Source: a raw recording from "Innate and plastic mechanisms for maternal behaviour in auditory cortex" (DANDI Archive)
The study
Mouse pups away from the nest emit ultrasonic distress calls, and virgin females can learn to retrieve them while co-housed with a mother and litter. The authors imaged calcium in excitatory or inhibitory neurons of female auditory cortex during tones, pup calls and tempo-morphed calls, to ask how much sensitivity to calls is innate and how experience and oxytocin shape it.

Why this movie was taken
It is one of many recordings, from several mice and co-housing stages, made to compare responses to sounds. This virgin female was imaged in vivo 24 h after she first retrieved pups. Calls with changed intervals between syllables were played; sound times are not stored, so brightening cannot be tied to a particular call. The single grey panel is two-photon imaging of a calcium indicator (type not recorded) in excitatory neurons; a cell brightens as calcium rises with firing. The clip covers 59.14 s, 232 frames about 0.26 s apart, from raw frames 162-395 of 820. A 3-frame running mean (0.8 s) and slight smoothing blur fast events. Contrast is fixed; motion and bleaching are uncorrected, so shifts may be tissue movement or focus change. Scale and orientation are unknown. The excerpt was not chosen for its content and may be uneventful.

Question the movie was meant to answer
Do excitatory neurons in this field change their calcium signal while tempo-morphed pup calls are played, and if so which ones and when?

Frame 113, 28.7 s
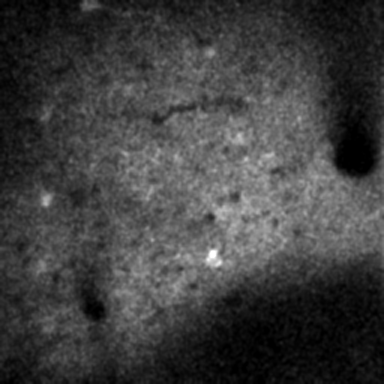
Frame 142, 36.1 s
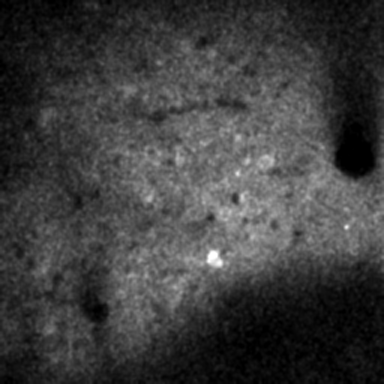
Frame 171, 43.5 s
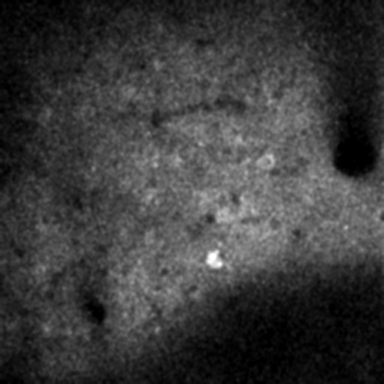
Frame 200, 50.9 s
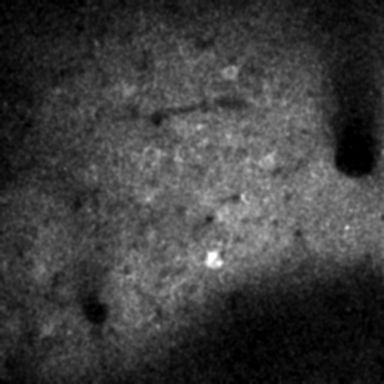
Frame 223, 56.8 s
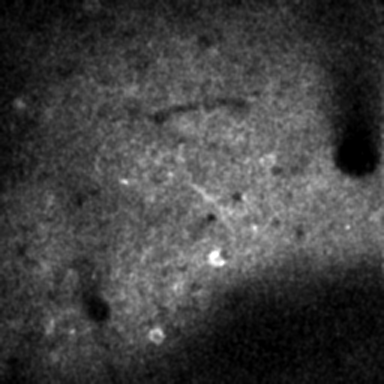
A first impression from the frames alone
A straight neurite and a distant punctum light together at least three times, as if they are parts of one arbor. Seen: the straight process is visible near 25.3, 48.9 and 56.8-57.3 s, with a fainter trace near 21.8 s. At 25.3, 48.9 and 56.8-57.3 s a small spot well away from its end appears at what looks like the same tissue position. At 56.8-57.3 s a second spot appears between them. The notes treated the neurite events separately and did not report the recurring spot. Inference: one axon or dendrite weaving through the plane would show a long in-plane piece and isolated cuts that brighten together. Alternatively, two different cells may share input. The set recurs without the curved neurite at 25.3 and 48.9 s, so it is a separate functional unit.

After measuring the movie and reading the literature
Distant nerve-fibre pieces flash together: probably one cell
In the auditory cortex of one mouse, a straight stretch of nerve fibre and a small spot about 80 pixels away clearly brightened together three times in a minute and perhaps a fourth, most simply because both are pieces of one nerve cell's branch passing in and out of the imaged slice.

What cannot be tested comes first: there is no z-stack to trace the pieces, no unaveraged frames, and no sound times. That one cell is involved is therefore inferred.

What is seen: a thin straight process in mid-field has four calcium events, at about 22.0, 25.6, 48.6 and 57.6 s. A spot about 78 pixels away passes the same threshold in three of the four, with only a small bump in the first. A second spot, near the line of the process's upper end, passes in one of four, with small bumps in the others. Neither spot passes threshold at any other time. The masks came from the last event, so the fair test is the earlier 215 frames: correlations with the process are 0.56 and 0.48, above all circular shifts, and 0.59 and 0.47 once motion, focus and brightness are removed.

Against this, correlation outside the events is essentially zero, so everything rests on four events. Relative brightness varies, onset order is inconsistent by 1-2 frames, and two unrelated places show bumps as large as the nearer spot's in the same early windows, although they are also active elsewhere and follow the process poorly. The ring-shaped cell the process points towards stays quiet.

Could processing have made it? The 0.8 s running mean can hide lags and make near events look simultaneous, and excerpting limits us to four events. Neither links two distant places repeatedly, nor does the fixed contrast. A single plane is probably why one branch would look like separate pieces.

The best explanation, about 80% for the process and far spot, is one dendrite or axon weaving through a thin optical section. Two cells sharing input remains the main rival. The nearby curved process was silent in the first three events but peaked just before the fourth.

Similar patterns, separated patches sharing at least two transients, appeared in three of four other movies; motion is not excluded in one of them, and the screen missed the main-movie set, so absence elsewhere means little. In another recording of the same field the set was silent.

The record does not mention this and the paper could not be opened. The nearest opened paper, PMC9233502, traced auditory cortex dendrites and found branches of one cell usually active together. PMC12121936 describes one structure appearing as distant disconnected regions and groups them by correlation. Nothing is new in principle: this is an ordinary pattern, useful as a reminder to merge such fragments before counting them as separate units.

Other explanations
1. Different cells sharing input, about 16%. For: sounds were playing; somata (18,104) and (154,336) are active near the last event; A-neurite amplitude is not fixed; two unrelated places, (92,278) and (70,333), also show small bumps (z 2.8-3.3) in all three early windows, as large as B's. Against: those two also have 4 and 11 high frames outside the windows and held-out r of only 0.29, versus 0.56 for A and 0.48 for B; A and B never fire alone. (They were picked by the screen, so their agreement is selected.) Cannot be tested directly without sound times.
2. Movement bringing static bright structures into plane, about 3%. Against: regression leaves the correlations unchanged; for frames 190-192, 65 frames have the same shift and 5 have the neurite lit. Less decisive elsewhere: 7 of 27, 3 of 21 and 1 of 4 matching frames were lit, mostly the event frames themselves, and the last event has only 4 matches. Axial motion was judged only by image similarity.
3. Chance or noise, about 1% for A; higher for B's separate early bumps.

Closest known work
Nearest: PMC9233502 (opened by passages): layer 2/3 tuft dendrites in mouse auditory cortex traced to the soma; branches of one neuron typically have similar activity (their event-based measure 0.69-0.74, not Pearson r), with occasional single-branch events. Same area and phenomenon; differs in tracing, fear conditioning and timed sounds. Left as new: nothing in principle, only an untraced example in another mouse.
PMC12121936 (opened by passages): single axons and dendritic branches come in and out of the field, so one structure appears as disconnected, far-apart ROIs; groups them by correlation. Same reading; differs in region (CA3 axons in CA1) and in having a ground-truth test. Its example cut-off is r = 0.8, which our all-frame pairs (0.74-0.79) do not reach.
PMC6974354 (opened by passages): layer 5 tuft branches of one V1 neuron, r = 0.92, under 3% branch-specific events; sparse labelling and reconstruction.
PMC12488484 (opened by passages): corticostriatal axon pairs with r above 0.7 taken as likely the same neuron, though boutons on one axon can differ.
PMC6664352 (title and abstract opening only): review of soma, axon and dendrite signals.

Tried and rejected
Spot (255,228) as another member: one weak event, r 0.31, 0.15 on frames 1-215. Ring cell (222,238) as parent soma: no event above 4 s.d., r 0.19. Soma (243,138): one long transient at 99-109 overlapping only event two, r 0.17. Somata (18,104) and (154,336): overlap only event four, and are active at other times. (92,278) and (70,333): small bumps in all four windows but also other activity and low r. Ordered spread from spot to neurite: A and B lead by 1-2 frames in event four, A lags by one in events two and three; tissue moved about 1.6 px in event four and the 3-frame mean forbids such claims. My first report said the pieces peak in the same frame each time and that nothing else follows all four events; both were too strong and are corrected here. One run failed on a type error and was repeated.

